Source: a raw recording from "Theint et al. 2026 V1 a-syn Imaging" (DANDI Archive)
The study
Lewy body dementias involve alpha-synuclein aggregates in cortical neurons and impaired visual perception. The authors injected primary visual cortex (V1) of Thy1-jRGECO1a mice with alpha-synuclein pre-formed fibrils, which seed aggregates, or a control solution, and imaged the mice awake through a cranial window over the following months.

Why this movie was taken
It is one of many recordings collected to compare spontaneous and visually evoked activity. Mouse 465, awake and head-fixed, faces a black screen 2 months after injection; the file does not say which injection it got. Two-photon imaging of upper-layer V1. jRGECO1a brightens in neurons and their processes when they fire; it does not report aggregates. Left: fluorescence. Right: rise above baseline (dF/F, 0 to +78%) in the same field, each pixel's baseline being its 30th percentile in this clip; faint flickering grain is photon noise. Pixels 1.1 µm. 150 frames, 0 to 59.6 s, about 0.4 s apart, each averaging 4 raw frames (10 Hz), so fast events are blurred. The clip is 600 of 3000 raw frames, not chosen for content. Frames are rigidly aligned; motion in depth remains and bleaching is uncorrected. No stimulus events are listed.

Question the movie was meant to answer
Which neurons or processes change in brightness without a visual stimulus, when, where and how often?

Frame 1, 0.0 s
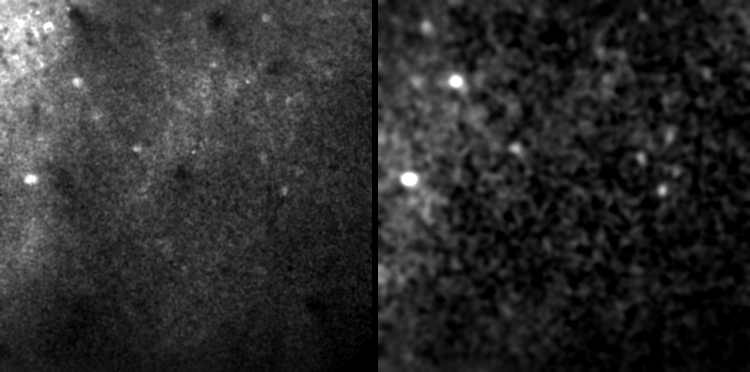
The tissue is upper-layer visual cortex in an awake mouse, where Thy1-driven jRGECO1a mainly labels excitatory pyramidal neurons. When such a neuron fires, calcium enters through voltage-gated channels and binds the sensor, which brightens. Pumps and buffers then clear the calcium: in V1 of other Thy1-jRGECO1a mice the signal halved in only 0.11 to 0.18 s (PMC6181368), so a burst can be largely gone by the next frame. Without a visual stimulus, firing comes from recurrent cortical input, thalamic drive, and changes in arousal or movement. The recording asks which neurons take part and how often. Seeded alpha-synuclein could alter that pattern, but the injection is unknown and aggregates are not reported.

At this moment activity is sparse. Two compact structures, probably small somata or thick dendrites cut across, are at or above the top of the dF/F scale, and several others are weakly raised while most of the field sits near baseline. Because the clip starts here, these calcium rises may have begun earlier. The bright corner patch contains a few ring-like profiles, consistent with somata whose nuclei exclude the sensor, yet shows little rise, so resting brightness is not firing. Dark gaps are probably vessels. The faint, diffuse elevation on that side may be neuropil activity, though early bleaching or depth motion could also produce it.

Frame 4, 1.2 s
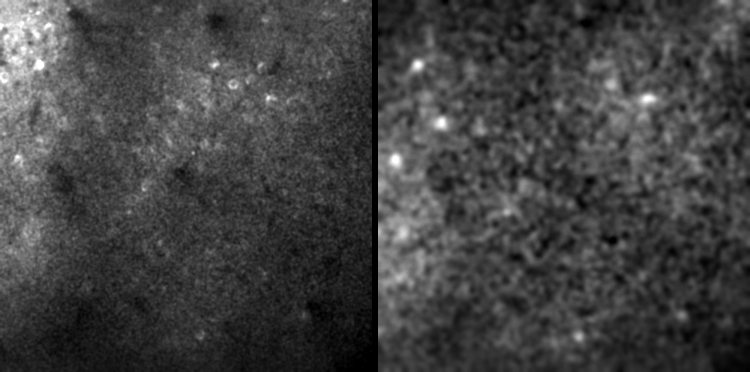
The two neurons that were brightest at the start stop firing and clear their calcium while others become active. Both fade in place: one goes from about 140% above its resting level to 54% by 0.4 s and 35% by 0.8 s, the other from about 154% to 75% and then 60%, with a trace still left at 1.2 s. Neither is cut off abruptly, and Thy1-jRGECO1a is fast enough to allow steeper falls (half-decay 0.11 to 0.18 s in other V1 recordings, PMC6181368), so the slower one probably kept firing at a declining rate.

A crescent-shaped profile, probably a soma, is strongly raised only at 0.4 s, which fits a short burst. By 0.8 s, three other structures near the bright patch have brightened together, and all remain raised at 1.2 s, so firing driven by shared input is plausible. A soma farther away climbs over the same two frames and nears the top of the scale. Several ring-shaped somata also become clearer there; a raised background of calcium can bring a dim resting cell into view, as can a small focal shift.

At 1.2 s most of the field rises by about a fifth, probably through neuropil activity driven by common input or arousal.

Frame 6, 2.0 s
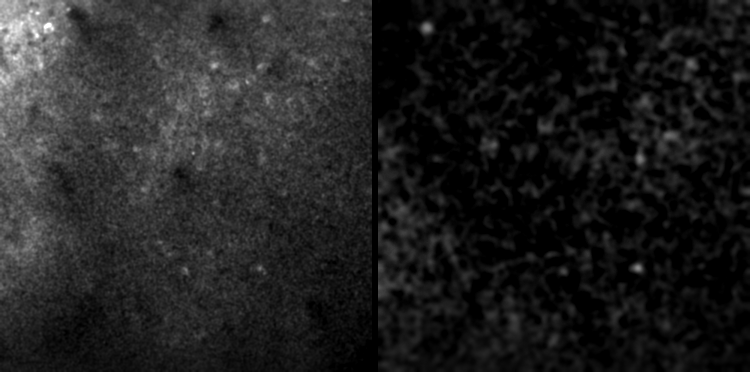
The shared rise is ending: by 2.0 s most of the field is back at baseline, with only a weak elevation left beside and below the bright patch. Neuropil calcium is probably clearing as common synaptic input or arousal drops. The fall is spread over two frames, slow enough for this sensor.

The three structures near the bright patch fade in step, to about half by 1.6 s and to near baseline by 2.0 s. Such matched decays fit neurons or processes that shared one input and stopped together; a focal shift could also tie them, but neither the dark vessels nor other resting profiles change with them. The compact signal farther away fades over the same interval. A compact soma climbs gradually from 0.8 s to a modest peak at 1.6 s, and a ring-shaped neighbour is raised about equally at 1.2 and 1.6 s. Both are near baseline by 2.0 s, when the ring-shaped cell's outline is faint against the noise, as expected of a cell with weak resting fluorescence.

At 2.0 s a soma in the bright patch and a small structure deeper in the field stand out against the low background. Either may be firing, but one frame cannot show a time course.

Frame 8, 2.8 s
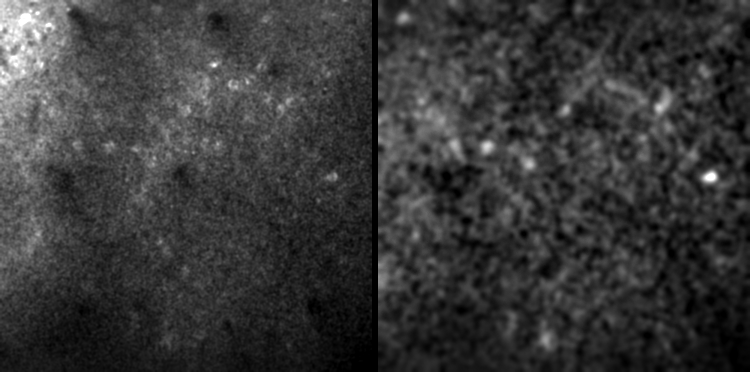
A second field-wide rise begins within about a second of the last one ending, building through 2.4 s to 2.8 s. Renewed common input to the neuropil, perhaps with arousal, is the likelier cause, because the vessels keep their outlines and contrast while the tissue around them brightens; movement in depth cannot be excluded.

The best firing candidate is a compact soma far from the patch, absent at 2.0 s, modestly raised at 2.4 s and at the top of the scale by 2.8 s. That climb fits calcium building up during a burst. Nearer the patch, two small profiles rise together from 2.4 s and stay raised at 2.8 s, one of them looking elongated, so both may be active cells or dendrites. Thin, faint lines, probably dendrites, also appear at 2.8 s, through calcium entry or refocusing.

The two signals left open at 2.0 s are gone by 2.4 s, so any firing there was brief.

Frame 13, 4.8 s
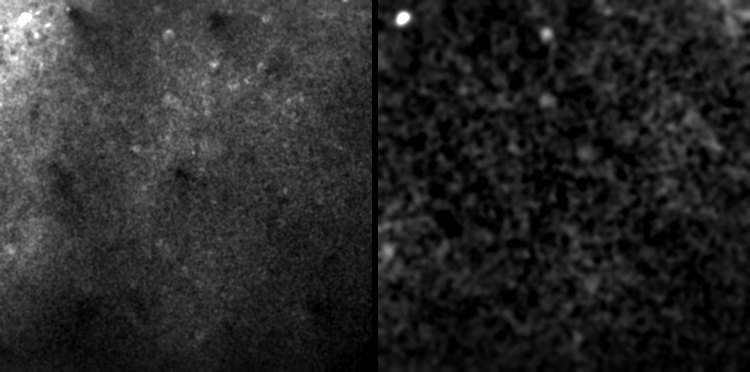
The clearest firing candidate so far is a soma inside the bright patch. It is weakly raised at 2.8 and 3.2 s, jumps to the top of the dF/F scale by 3.6 s and stays there through 4.8 s while the surrounding field falls. A fast rise and sustained signal in one fixed place fit repeated spiking, with calcium entering faster than it is cleared; a lasting focal shift should have changed its neighbours too.

The field-wide rise peaks near 3.2 s and ebbs by 4.8 s, a graded decline that suits waning neuropil input. A diffuse elevation below the patch outlasts it until about 4.0 s, with spots inside it peaking in turn, perhaps local neuropil or separate small processes.

The distant soma that peaked at 2.8 s fades over three frames, to about half at 3.2 s, a trace at 3.6 s and near baseline at 4.0 s, which supports a burst followed by calcium clearance. The crescent-shaped soma of 0.4 s, near it, is raised again at 3.2 s, dims, and peaks a second time at 4.4 s before falling by 4.8 s. Repeated brief firing at one position is the simplest reading. Two other somata are modestly raised at 4.8 s.

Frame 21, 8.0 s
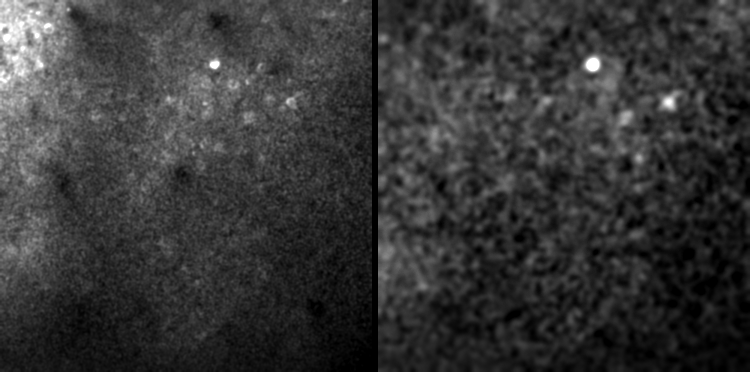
Several somata away from the bright patch begin to fire within the same 0.4 s. One compact soma goes from near baseline at 7.6 s to the top of the dF/F scale at 8.0 s, about double its resting fluorescence. It is the cell modestly raised at 1.6 s and again at 5.6 s, always visible at rest in this place, so a burst of spikes with rapid calcium entry fits better than a cell moving into focus. A second soma, farther from the patch, rises almost as far, and a third reaches about half the scale. Such coincident onset suggests shared input. One frame cannot yet show how any of these signals decays.

The patch soma that I favoured fades in place, modest at 5.2 s and gone by 6.0 s. That fits calcium clearance once firing stops and supports the earlier reading.

Between them the field falls below baseline, lowest near 7.2 s, then rises broadly by 8.0 s, as common input or arousal wanes and returns. A spot beside a vessel is raised at 6.0 s, lost by 6.8 s, strongest at 7.6 s and weaker at 8.0 s; it lies on a small bright punctum, so brief process activity or a slight lateral shift could explain it.

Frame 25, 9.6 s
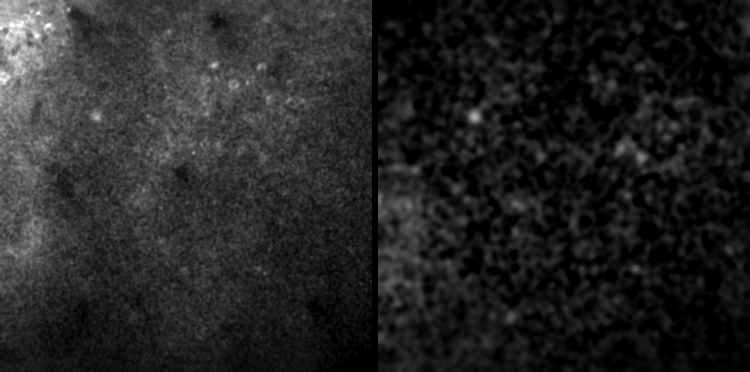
The firing candidate from 8.0 s now has a decay that supports a burst. The soma stays at the top of the dF/F scale through 8.4 s, drops to a modest rise by 8.8 s and is near baseline by 9.2 s, yet its resting outline remains visible at 9.6 s. It therefore probably stopped firing and cleared calcium. The two somata that joined it fade over the same frames, both weak by 8.8 s, so the group shared one brief episode.

Another compact soma, closer to the field's centre, fires slightly later: faint at 8.0 s, near the middle of the scale at 8.4 s, at the top at 8.8 s, then fading in place to a trace at 9.6 s. Its resting fluorescence barely exceeds its surroundings, so it is hard to see except when active. A soma beside a vessel, a neighbour of the first, follows with a rise at 8.8 and 9.2 s. The staggered onsets suggest separate bursts within one active period rather than one synchronous event.

Below the bright patch, two spots peak in turn and vanish by 9.6 s, leaving a diffuse elevation, perhaps neuropil, as most of the field falls towards baseline. One soma is newly raised against that decline.

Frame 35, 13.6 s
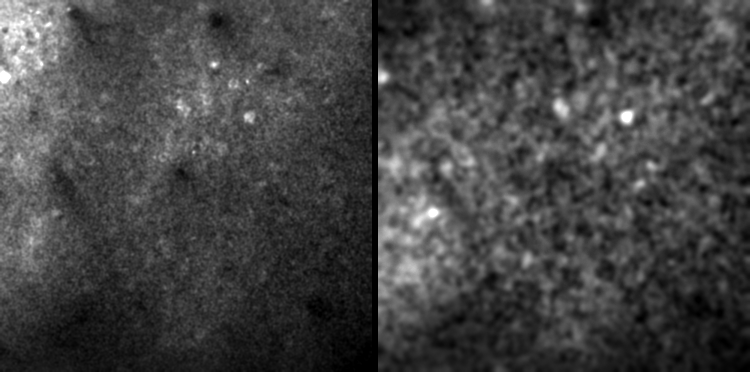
The field returns to a strong shared rise at 13.6 s after several quiet seconds, about a quarter above baseline, probably from renewed common input or arousal reaching the neuropil. It is strongest below the bright patch and only weak at 13.2 s. The probable vessel there keeps its contrast, which argues for calcium more than for a shift in depth.

During the preceding lull, a few somata act individually. The compact soma that burst at 8.0 s is the most active: it rises at 11.2 s, reaches the top of the dF/F scale at 12.0 s, sags to a modest level at 12.8 s and is near the top again at 13.2 s, fitting two bursts in quick succession. Its neighbour beside a vessel is raised with it from 11.2 to 12.0 s, so the two may share input. The patch soma of 3.6 s fires again at 12.0 to 12.4 s, when two more somata away from the patch also rise. A spot below the patch fades in place between 11.6 and 12.8 s.

Another soma is raised at 10.4 and 10.8 s, falls silent, then returns from 13.2 s to the top of the scale at 13.6 s. Each rise spans two frames in the same place, so repeated firing is the likelier reading.

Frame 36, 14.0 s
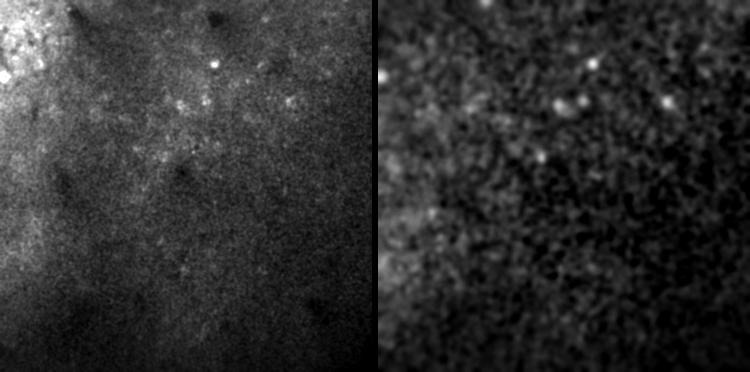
The shared rise loses more than half its height within 0.4 s, from about 26% to 12% above baseline across the field, and holds better on the patch side, including an elevation below the patch. That pace is what calcium clearance predicts once common input stops: a signal that halves in about 0.15 s (Thy1-jRGECO1a in other V1 recordings, PMC6181368) would leave roughly half after one averaged frame. The tissue structure and vessels stay in place, so no loss of focus is needed, though it is not excluded.

The soma that had returned at the top of the dF/F scale falls to a weak signal, fitting the end of its short burst. A soma farther out, which also fired at 8.0 and 12.4 s, is raised instead.

The compact soma that fired at 8.0, 12.0 and 13.2 s brightens in place again as its surroundings dim, so it has resumed firing. A soma nearer the patch stays raised from 13.6 s. Two profiles at the edges of the field stay raised, one beside the patch, so sustained firing remains possible there.

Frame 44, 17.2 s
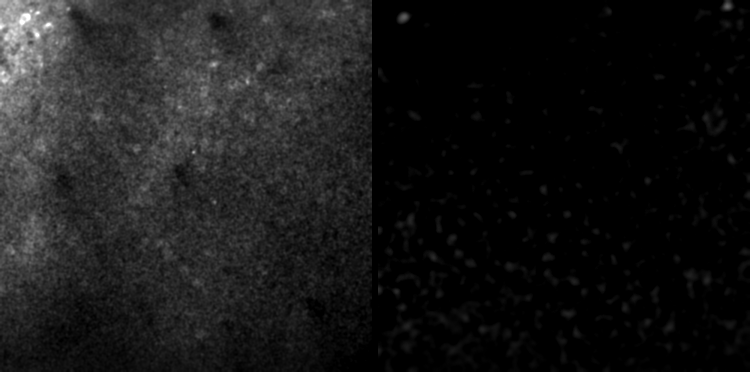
The compact soma active at 14.0 s keeps firing for another second, then stops: it is near the top of the dF/F scale at 14.4 s, sags at 14.8 s, returns to the top at 15.2 s, weakens from 15.6 s and is near baseline by 16.8 s with its resting outline still visible. The dip suggests two bursts, followed by calcium clearance. It has now been the most active cell for five seconds. The other somata raised around it at 14.4 s are back near baseline by 15.2 s, and both edge profiles are lost by 14.4 s, so firing there was short.

A brief field-wide rise peaks near 15.6 s. Beside the bright patch one profile builds from 14.8 s, peaks at 15.6 s and fades in place by 16.4 s, and a second follows a similar course to 16.4 s, so both probably fired with the shared input.

The patch soma that fired at 3.6 and 12.4 s fires a third time, reaching the top of the scale at 16.4 s and fading to a weak rise by 17.2 s. Nearly the whole field drops below baseline between 16.8 and 17.2 s; waning neuropil input could do this, since the preceding rise was small, but changed light collection cannot be ruled out.

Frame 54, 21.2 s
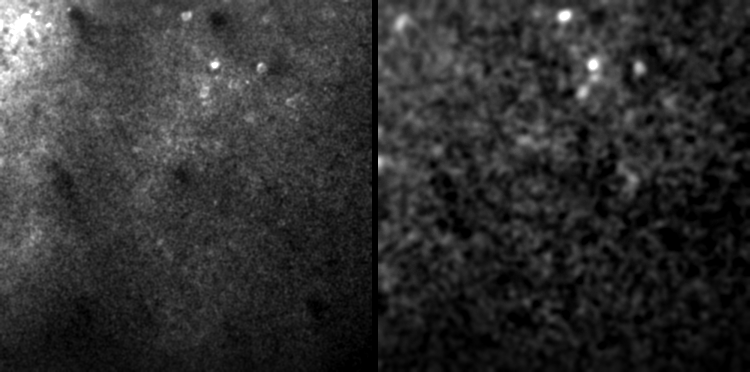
After about two quiet seconds, a few neurons become active, and a shared rise follows at 21.2 s. The best-tracked is the soma beside a vessel that fired with its compact neighbour at 11.2 to 12.0 s. It is near baseline at 19.2 s, more than doubles its resting fluorescence by 20.0 s, is still strong at 20.4 s and remains clearly raised at 21.2 s. That slow fall, far longer than the sensor's own decay, implies continued firing at a declining rate.

By 21.2 s the compact neighbour itself reaches the top of the scale, as it did at 8.0, 12.0 and 13.2 s. It was visible in place throughout with little dF/F rise, so another burst is likely. A soma at the edge of the field, beside another vessel, goes from near baseline to the top of the scale in the same step, and a third soma rises to about two-thirds of it. The patch soma fires again with them. Such a shared onset across scattered cells, as the neuropil rises, points to common input or a change in arousal.

The patch soma's earlier burst had fully cleared by 18.0 s.

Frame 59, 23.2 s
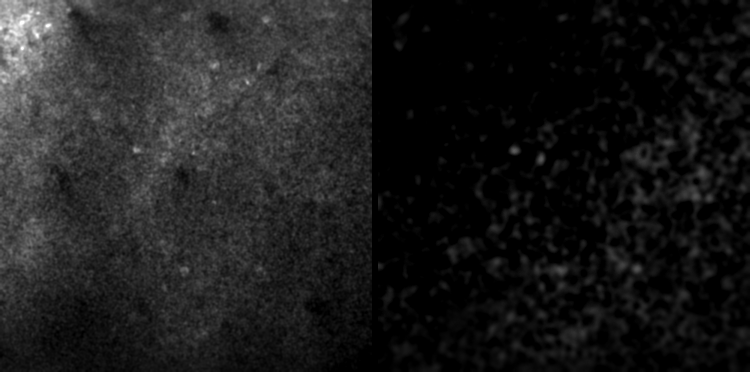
The shared rise lasts about a second and a half, then gives way to a sharp drop, while individual neurons end their bursts at different times. The compact soma that reached the top of the dF/F scale at 21.2 s is near baseline by 21.6 s with its small resting profile still there. Thy1-jRGECO1a halves in about 0.15 s (PMC6181368), so a short burst followed by clearance explains this. The ring-shaped soma near the edge vessel lasts longer: it stays raised at 21.6 s, dims, partly recovers at 22.4 s and is gone by 23.2 s, which fits renewed firing. The patch soma likewise stays modestly raised until 22.4 s and is near baseline by 23.2 s.

Below the bright patch, one spot is raised at 21.6 and 22.0 s; another, farther away, appears at 22.4 s and fades in place at 22.8 s. Both could be short calcium events, though several others last only one frame.

By 23.2 s the patch side falls below baseline while the far side falls less. The neuropil's input may be ending unevenly across the field; profiles are slightly less distinct here than usual, so some depth motion or altered light collection may add to it.

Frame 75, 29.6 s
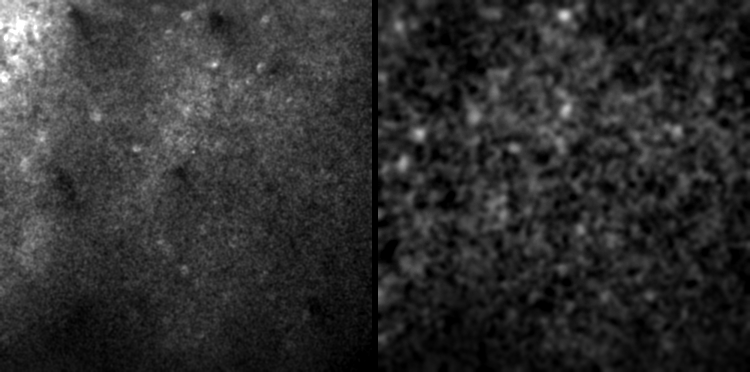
Several neurons fire one after another against a quiet background, and weaker shared rises come at 26.4 and 29.6 s. First, a soma in the bright patch, the one left open at 2.0 s, nears the top of the dF/F scale at 23.6 s and is back near baseline by 24.0 s, fitting a short burst. The field is at its lowest at 24.8 s, and at 25.2 s the vessel-side soma that fired at 20.0 s nearly doubles its resting fluorescence. It falls to a trace by 25.6 s, as expected if a short burst is followed by calcium clearance.

At 26.4 s two somata beside an edge vessel brighten together, with the longer-lasting patch soma firing as well. One of the pair fades steadily and is weak at 27.6 s. The other, which fired at 21.2 s, drops at 26.8 s, recovers at 27.2 s, is silent by 27.6 s, then rises again through 29.2 and 29.6 s in the same place, so repeated firing is the simplest account. A distant soma is strongly raised only at 28.4 s; its resting fluorescence is weak, which would leave little outline before or after.

By 29.6 s several profiles emerge below the patch as the field rises, probably through common input or arousal.

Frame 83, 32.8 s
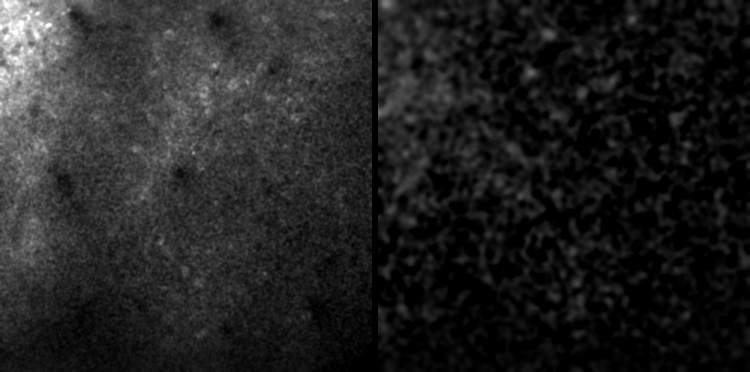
Several neurons fire in turn as the shared rise, present through 30.8 s, gives way. One compact soma away from the bright patch is strongly raised at 30.0 s, sags to about half by 30.4 and 30.8 s, recovers at 31.2 and 31.6 s and is weak by 32.0 s. Two bursts with incomplete clearance between them are plausible. The soma beside the edge vessel peaks at 30.0 s and fades stepwise until about 31.2 s, supporting firing there.

The most active compact soma fires again at 30.4 s and is weak 0.4 s later. A neighbour, last raised at 20.4 s, rises with it, falls silent at 31.2 s and reaches near the top of the dF/F scale at 31.6 s, then fades in place through 32.4 s. A third soma brightens with that second burst and decays in parallel, so the two may share input. At 32.0 s a soma just below the patch brightens close to the top of the scale for one frame, a burst too brief to judge by its decay.

The field weakens unevenly: both sides dip near 31.2 s, recover by 32.4 s, and the patch side stays weakly raised at 32.8 s as the far side drops. Neuropil input may differ across the field, though altered light collection could contribute.

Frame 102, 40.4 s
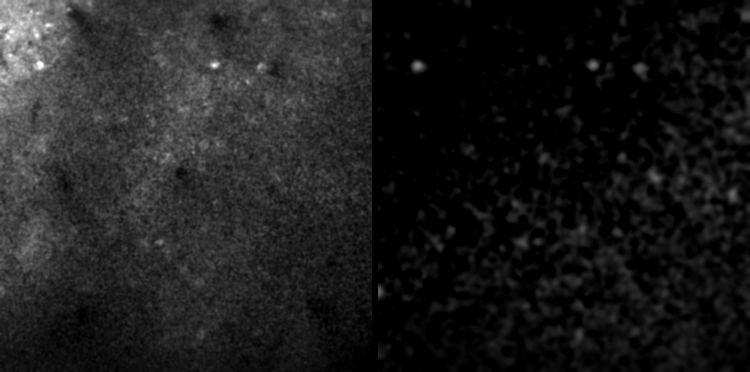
Individual neurons fire while shared activity stays weak. A soma inside the bright patch, the one that burst at 23.6 s, is near baseline at 34.0 s, at the top of the dF/F scale at 35.2 and 35.6 s and back near baseline at 36.0 s. Its surroundings are at or below baseline at its peak, so a burst with rapid calcium entry and clearance fits well. Just before it, at 34.8 s, the vessel-side soma fires briefly. At 38.4 s the soma farther out that fired at 8.0 s doubles its resting fluorescence, stays strong at 38.8 s and is quiet by 39.2 s; two others rise at 38.8 s, one just below the patch and one distant.

Another soma, at the patch's edge, is raised at 36.8 s, near baseline from 37.2 to 39.2 s, and near the top of the scale at 40.0 s, falling by 40.4 s. It has probably fired twice, at the place that also brightened at 0.8 s.

At 40.4 s the most active compact soma begins a weak rise in its usual place; its vessel-side neighbour shows almost none.

A weak broad rise at 36.8 s collapses to the field's lowest level so far by 37.2 s. The patch side then stays low while the far side is faintly raised, perhaps uneven neuropil input or altered light collection.

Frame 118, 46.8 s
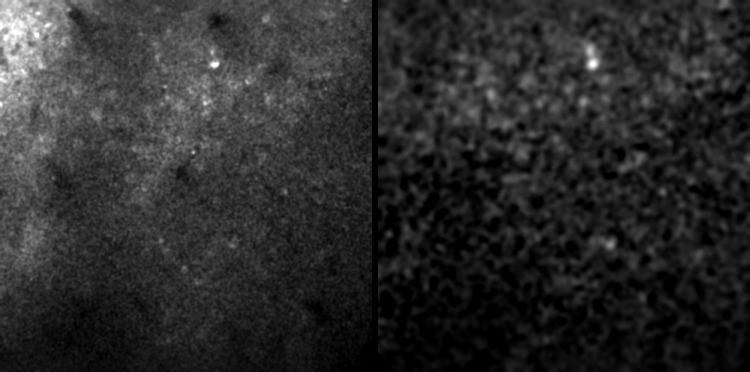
The most active compact soma away from the bright patch fires twice more. Its weak rise at 40.4 s peaks at a modest level at 40.8 s and is near baseline by 41.2 s, with its resting profile still visible at 42.4 s, which fits calcium clearance after a short burst. It stays quiet through 46.4 s, then nears the top of the dF/F scale in the same place at 46.8 s. This is the cell that also fired at 8.0, 11.2 to 15.2, 21.2 and 30.4 s. An adjoining spot brightens with it, perhaps its own dendrite or a neighbouring cell. The vessel-side neighbour shows no clear rise with the 40.8 s burst, so the pair do not always act together.

The soma at the patch's edge fires again at 40.8 s, 0.8 s after its 40.0 s peak, is near baseline by 41.2 s, and is faintly raised at 42.0 and 43.6 s, which strengthens the case for repeated firing. Several scattered somata are raised for a single frame at 43.6 s, while ring-shaped profiles seen at 44.8 s show little rise, so a visible outline need not mean activity.

The field is lowest at 41.6 s and rises at 46.8 s, mostly around the active soma and toward the patch, probably through shared neuropil input.

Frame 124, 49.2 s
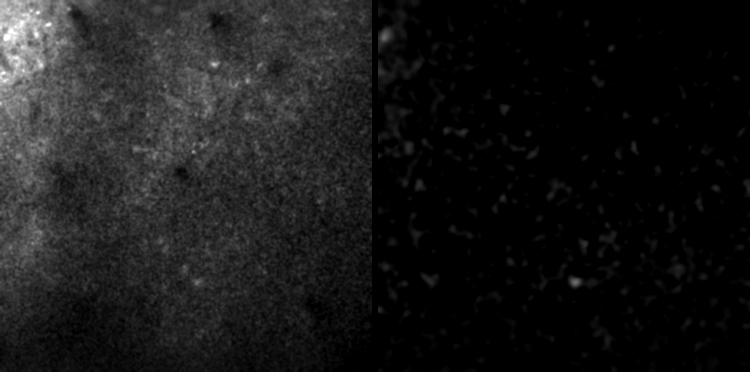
A coordinated episode takes in several neurons as the field-wide rise builds to 47.6 s and ebbs until nearly everything is below baseline at 49.2 s. This fall is graded, about 19%, 15%, 7%, 2% and then -7% relative to baseline, and fits waning neuropil input.

The compact soma that fired at 46.8 s leads: it drops to a modest rise at 47.2 s and is near baseline by 47.6 s, with its resting profile still visible at 49.2 s. The adjoining spot fades faster, by 47.2 s; a thin process can clear calcium sooner than a soma, so its identity stays open.

Beside the bright patch, a soma climbs from weakly raised at 47.2 s to the top of the scale at 48.0 s, falls at 48.4 s and is near baseline by 48.8 s. That full rise and decay over four frames fits a burst. Two somata away from the patch also rise, one peaking at 47.6 s and one at 48.0 s. A spot below the patch and a distant soma stay strongly raised, with a shallow dip, from 47.2 to 48.4 s, then fall at 48.8 s. So many sites peaking within a second suggests common drive, perhaps arousal, although a focal shift could add to their joint loss.

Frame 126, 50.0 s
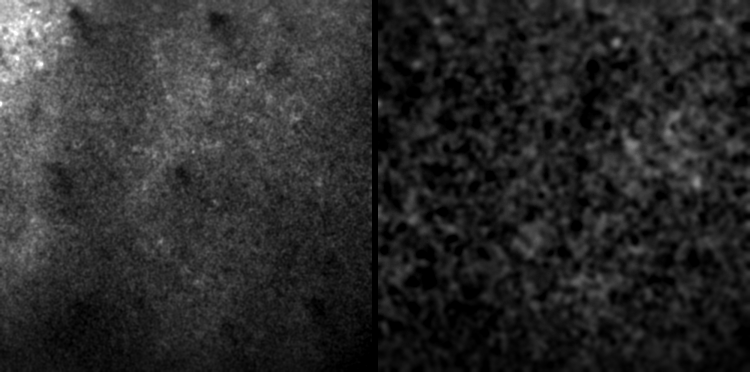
The field climbs back from its low within 0.8 s to a weak, broad rise at 50.0 s, strongest on the side far from the bright patch. Renewed common input to the neuropil could explain this, with some contribution from depth motion still possible.

A few somata brighten together at 49.6 s, none to a sustained high level. The soma at the patch's edge, which fired at 40.0 and 40.8 s, rises sharply, then is only faintly raised at 50.0 s while its profile stays visible in the same place. A brief burst followed by calcium clearance fits, since this sensor can lose most of its signal in one frame. Two far-side neighbours keep weak signals at 50.0 s, one ring-like, so they may still be active. The vessel-side soma rises modestly at 49.6 s and sinks into the raised background by 50.0 s, a small event at a site that has fired several times.

Thin straight lines, probably dendrites, stand out at 49.6 s, one reaching toward the distant soma left weakly raised at 49.2 s. They show little dF/F rise, so they more likely entered focus than filled with calcium.

